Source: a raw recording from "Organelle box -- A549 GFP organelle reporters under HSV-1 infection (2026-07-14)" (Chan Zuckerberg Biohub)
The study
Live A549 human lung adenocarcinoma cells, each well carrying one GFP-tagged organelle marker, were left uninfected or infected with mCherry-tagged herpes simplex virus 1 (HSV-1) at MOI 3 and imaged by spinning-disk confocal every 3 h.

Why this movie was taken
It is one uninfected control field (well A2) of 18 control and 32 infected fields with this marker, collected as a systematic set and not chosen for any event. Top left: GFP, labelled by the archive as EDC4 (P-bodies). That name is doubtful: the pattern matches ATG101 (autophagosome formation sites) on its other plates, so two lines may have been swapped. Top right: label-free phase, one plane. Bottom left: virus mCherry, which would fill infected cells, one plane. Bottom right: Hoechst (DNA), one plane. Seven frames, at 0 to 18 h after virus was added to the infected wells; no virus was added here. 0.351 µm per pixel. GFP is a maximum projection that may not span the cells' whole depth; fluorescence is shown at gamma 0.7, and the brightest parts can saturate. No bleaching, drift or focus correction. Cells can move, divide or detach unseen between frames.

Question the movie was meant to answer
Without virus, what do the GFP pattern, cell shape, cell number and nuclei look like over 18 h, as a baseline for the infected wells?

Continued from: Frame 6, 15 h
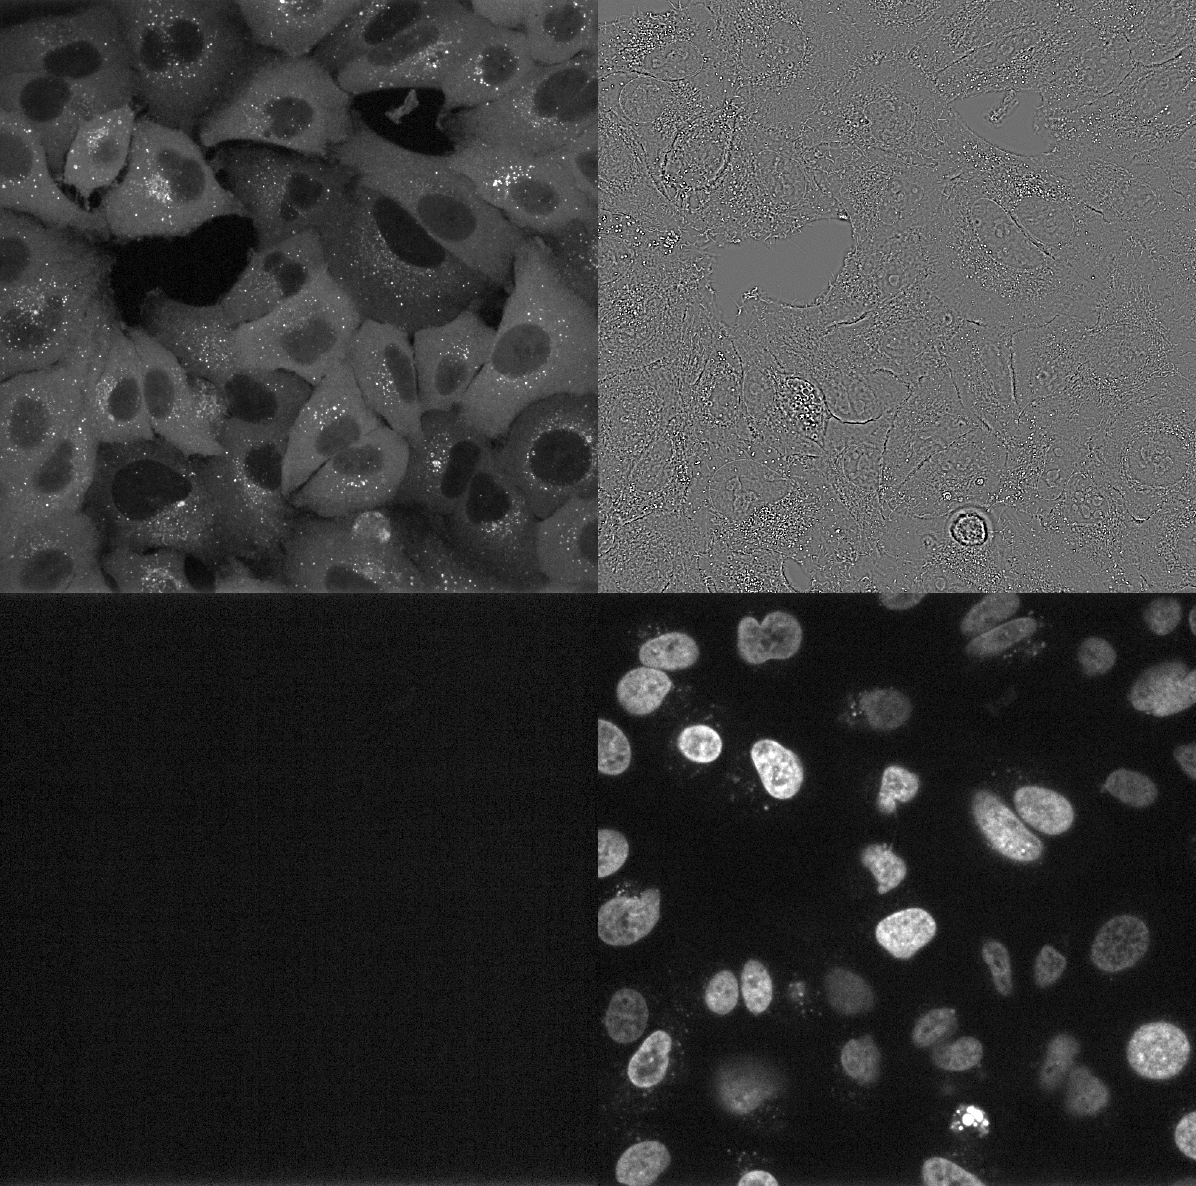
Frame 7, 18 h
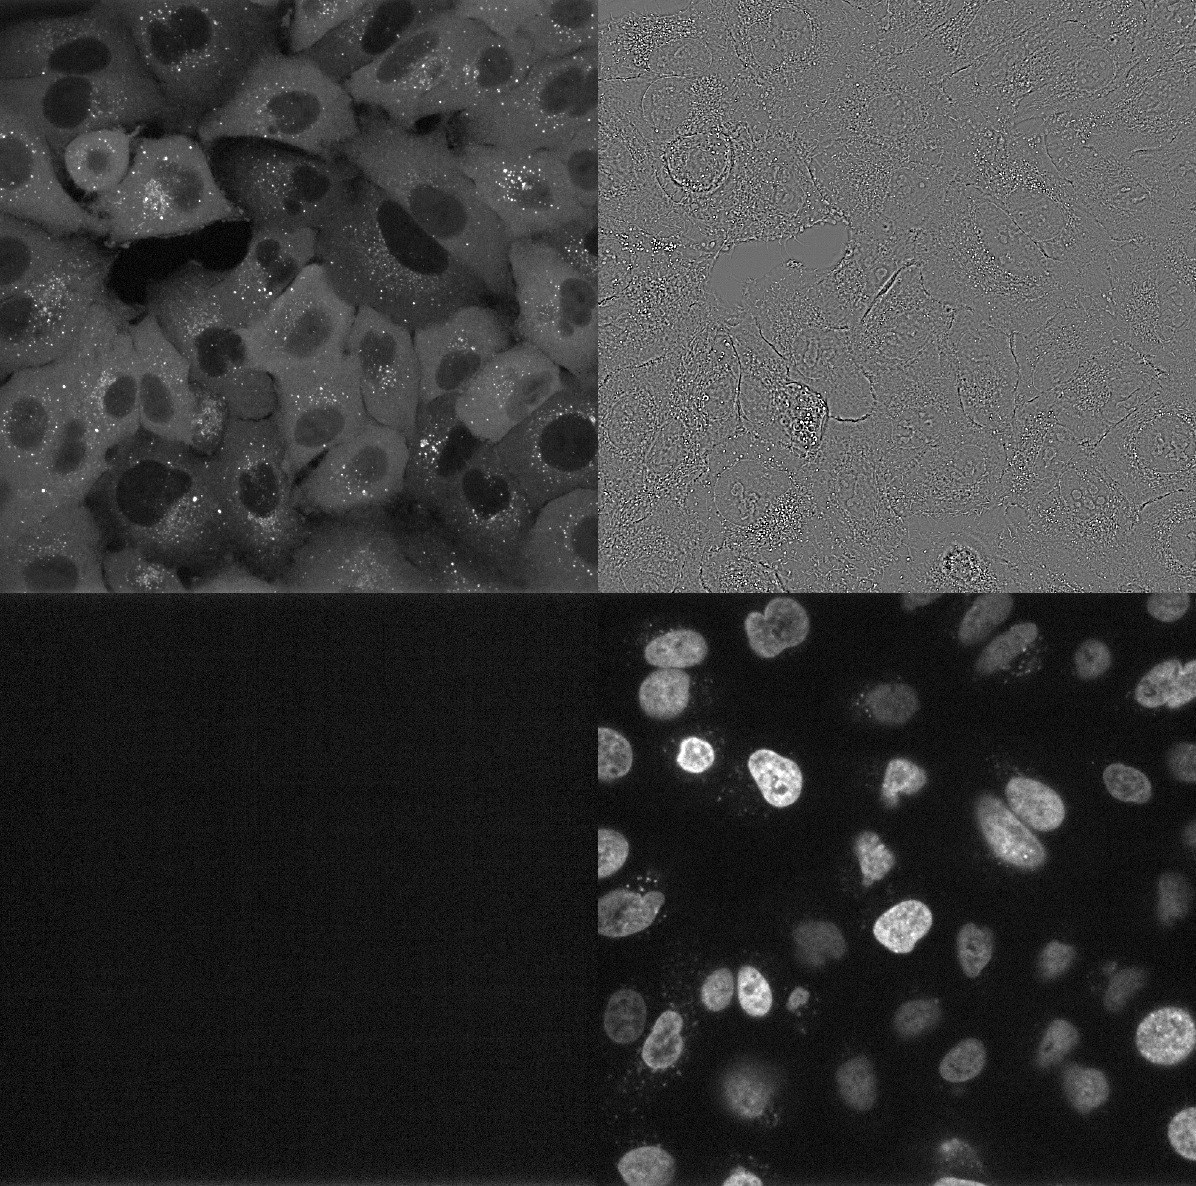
The sheet is approaching confluence, with about 89% of the field covered, while division and cell loss continue. Neighbours have sealed the upper-right gap and narrowed the central-left one. At the right, one cell with a large oval nucleus has been replaced by two equally bright cells with nuclei little more than half its area, about 35 µm apart with a boundary between them, so it divided unseen; a faint DNA body beside one could be a micronucleus. Both daughters again exclude the marker from their nuclei. The earlier sibling pairs have moved further apart, as respreading daughters do. The thread between the central daughters can no longer be seen, so the bridge may have broken or become too thin.

The apoptotic ball has lost its condensed marker and bright DNA, leaving a granular phase remnant beside a neighbour's nucleus: probably late breakdown or engulfment, though defocus could contribute.

At the upper left, the cell that had a ruffled edge at 0 h has rounded within a clear gap and lost its cluster of bright puncta. Its nucleus has shrunk by about 30% since 6 h and still excludes the marker, so the envelope is probably intact. Slow shrinkage suggests stress, early apoptosis or entosis, and makes mitotic entry unlikely.

The vacuolated body's DNA is compact again, so its specks at 15 h were largely a focus effect. Its total DNA signal is nevertheless only about a quarter of that at 0 h, a steeper loss than in neighbouring nuclei, so gradual digestion remains plausible. Puncta persist, but bright ones are now about half as dense per cell area as at 0 h; mCherry stays absent.

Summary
Uninfected A549 cells spread, divide and close free space while keeping a cytosolic marker that is largely excluded from nuclei, plus dozens of often juxtanuclear puncta. Islands broadened and contacts tightened, raising cover from 58% of the field at 0 h to 73% at 6 h and 89% at 18 h. Division became obvious from 6 h: a metaphase and new sibling nuclei at 6 h, further pairs at 9 h, two late divisions at 12 h that had finished by 15 h, and another by 18 h. Daughters respread and again excluded the marker, so the mitotic redistribution was reversible.

Loss was limited. Near the bottom edge, a cell that was blebbing at 0 h had clumped chromatin at 6 h and a collapsed DNA cap at 9 h, was a beaded apoptotic ball at 15 h and a remnant at 18 h. The ruffled cell of 0 h spread until 6 h, then drew in and was round by 18 h, its nucleus about 30% smaller than at 6 h.

Tight nuclear pairs were mostly not binucleate cells. The central pair has a boundary from the start, one nucleus of the lower-right pair divided alone, and a boundary separates the lower-left pair at 15 and 18 h. The two daughters of that lower-right division never show a clear border, so they could be one binucleate cell.

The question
Partly answered. Shape and number are clear: from 0 to 18 h, cells go from islands to a nearly closed sheet, and visible nuclei rise from roughly 28 to 43, although focus and migration across the field edge contribute. mCherry stays absent in every frame. Interphase nuclei remain mostly oval, with some lobed; mitosis (6 and 12 h) and apoptosis (9 and 15 h) therefore belong to the baseline and should not be credited to virus by themselves.

The puncta do drift. Bright ones fall from about 18 to 9 per 1000 µm² of cell area, with more than half of that drop in the first 3 h, and the median diffuse signal falls by about a fifth. Counted by contrast against the local cytosol, nearly all the loss comes in the first 3 h. A further field of this well and one of another show the same early fall; a second field of the other well stays level until 3 h and falls later. A third, denser field in one of these wells loses bright puncta at first and then recovers. An early fall in puncta per area in infected wells is therefore not by itself a virus effect. Spreading, stack depth and bleaching are not separated. Hoechst brightness is limited by focus, and four control fields do not give the full well-to-well range. The EDC4/ATG101 identity remains unresolved: dozens of puncta exceed the 3 to 9 P-bodies usual in mammalian cells (PMC3534667), which favours ATG101 only weakly.

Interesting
1. The central siblings keep lobed or notched nuclei from 6 to 18 h. They touch at 6 h, are joined by a Hoechst thread at 9 h and still by a very faint one at 15 h, but none is seen at 18 h. A chromatin bridge that lasts about 9 h fits the roughly 10 h reported elsewhere (PMC7347108) and may have left lasting envelope or chromosome defects. The shape and the 9 h thread are clear, the 15 h thread moderately so; the cause is moderately likely. Test with H2B and lamin reporters, Hoechst z-stacks every few minutes, and staining for bridge proteins and DNA damage.

2. Diffuse marker level differs between cells and seems to be inherited: the dim cell in metaphase at 6 h gives two dim daughters that stay dim to 18 h. This could reflect heritable expression or simply shared cytoplasm. Moderately sure, from few families. Test by tracking many lineages with raw integrated GFP and a second constitutive reporter.

3. The dying cell took at least 15 h from blebs and clumped chromatin to a beaded ball. Its chromatin had short arms at 6 h, but it stayed flat, so a slow death begun before 0 h is likelier than one that followed a failed mitosis. Moderate confidence, because 3 h gaps could hide a short mitosis. Test with frequent imaging of H2B, a cyclin B reporter and a caspase sensor.

